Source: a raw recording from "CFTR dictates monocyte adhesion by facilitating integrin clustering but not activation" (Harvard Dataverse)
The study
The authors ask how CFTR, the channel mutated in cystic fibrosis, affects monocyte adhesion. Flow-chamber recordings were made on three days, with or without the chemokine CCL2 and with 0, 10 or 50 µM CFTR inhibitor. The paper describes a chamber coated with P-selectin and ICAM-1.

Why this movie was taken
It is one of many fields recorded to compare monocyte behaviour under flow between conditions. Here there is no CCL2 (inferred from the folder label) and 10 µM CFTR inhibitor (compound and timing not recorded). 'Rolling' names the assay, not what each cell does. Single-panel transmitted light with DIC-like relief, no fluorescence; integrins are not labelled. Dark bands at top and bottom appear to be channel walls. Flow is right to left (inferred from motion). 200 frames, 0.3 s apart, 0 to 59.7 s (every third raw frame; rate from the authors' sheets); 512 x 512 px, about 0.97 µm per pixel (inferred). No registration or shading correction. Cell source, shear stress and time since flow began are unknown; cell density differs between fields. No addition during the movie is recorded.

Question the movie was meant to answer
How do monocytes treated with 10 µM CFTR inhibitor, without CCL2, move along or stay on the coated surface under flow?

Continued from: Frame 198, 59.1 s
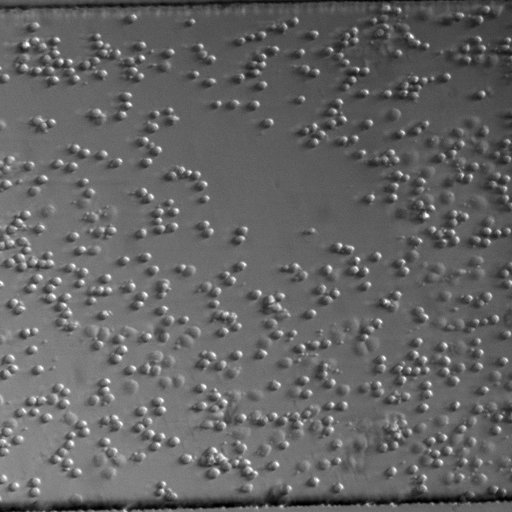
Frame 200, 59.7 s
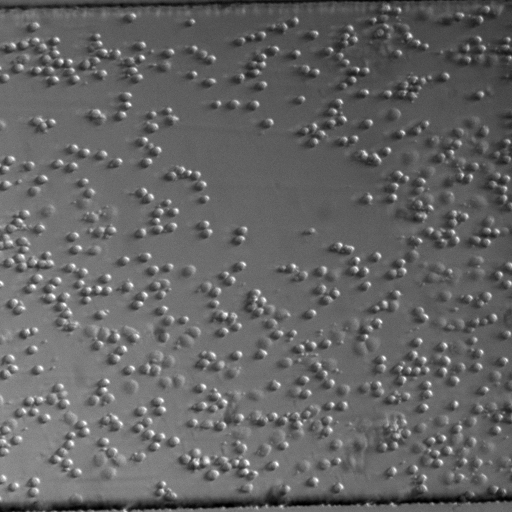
Monocytes keep up the relay to the last frame, and single cells appear to re-tether without a captor. At mid-channel, the tight knot leaps about 15–20 µm by 59.4 s, packs around the lone cell just downstream and stays there. It leaves fixed, blurred cells behind, probably attached ones that had helped hold it. Near the lower wall, a pack slides a similar distance onto a held cell that gives way by only about 2 µm, so the captor's wall bonds probably took the load. In the upper channel, a knot far downstream strings out into a row.

Nearby, one round monocyte leaves a blurred partner, jumps roughly 12 µm in 0.3 s, then nearly stops just short of the next cell. New P-selectin tethers probably caught it, since it touches no obvious captor.

Other singles stay fixed or roll at about 7 µm/s. Wall tethering therefore still works under CFTR inhibition, but its strength relative to untreated cells cannot be judged here.

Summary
Monocytes on this wall cycle between holding, slow rolling, clustering, release and recapture. At any time about six in ten of the sharp cells that can be followed hold below 0.3 µm/s (58% at first, 63% near the end). The others roll, with a median near 1.6 µm/s and a few at about 10 µm/s, as expected if cells hold different numbers of P-selectin bonds. At least 59 sharp, round cells shift less than 5 µm in the whole minute. Clusters behave differently: they lurch tens of micrometres, probably because many cells share few wall bonds, and stop on held cells. A flying group is caught at mid-channel by 0.3 s; at 17.4–17.7 s a lone slow cell stops another; at 27.0–27.3 s a knot releases cells that fly about 100 µm, apparently to the next captors; at 33.0–33.6 s stacked cells peel away over captors that stay. From 38.7 to 41.4 s a vacated site is refilled, so occupancy hides turnover. Long holds can end: a captor in place since 0 s was displaced at 27.3 s. The downstream third gains about 60% in sharp cells, without general arrest or spreading. Integrin and selectin contributions cannot be separated.

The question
The movie answers the descriptive question clearly for this field. With 10 µM CFTR inhibitor and no CCL2, most trackable monocytes hold for seconds, some for the whole minute, many roll, and groups are released and recaptured. Inhibition therefore does not abolish holding. Whether it changes holding cannot be judged from this field. Measured the same way, holding was 12% and 20% in two untreated fields of the same day, 5% and 48% in two other 10 µM fields, and 7% in one 50 µM field, all without CCL2. The spread within one dose is larger than any difference between doses, so the strong holding here may reflect position, time under flow or cell density rather than the drug. Moving cells were slower here (median 1.6 µm/s) than in the untreated fields (2.4–2.6), but two untreated fields at lower density are not enough to credit the inhibitor. Fields matched for shear, flow time and density, with CCL2, are needed.

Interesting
1. Wall-bound monocytes act as captors, so accumulation may partly measure cell-to-cell adhesion. Repeated stopping at held cells makes this fairly certain; the molecules are unknown. L-selectin or PSGL-1 blockade, and diluted cells, would test it.

2. Many round monocytes stay fixed while neighbours roll, although no chemokine was given. They could hold more selectin bonds, or have active integrin: in neutrophils, P-selectin under flow can itself extend β2 integrins within 30 s to 2 min (PMC9692129). I am confident of the long hold, much less of its cause. Blocking β2 integrins, or an antibody to their high-affinity form, followed by a shear ramp, could separate these.

3. The mid-channel gap stays sparse throughout, with 5 to 8 sharp cells in its core, while the wall downstream fills and flying clusters cross the gap. Wall ligand may be patchy there, or captors may simply be too few; I have low confidence in either. Staining P-selectin and ICAM-1, then comparing single-cell capture inside and outside the gap at low density, would distinguish them.

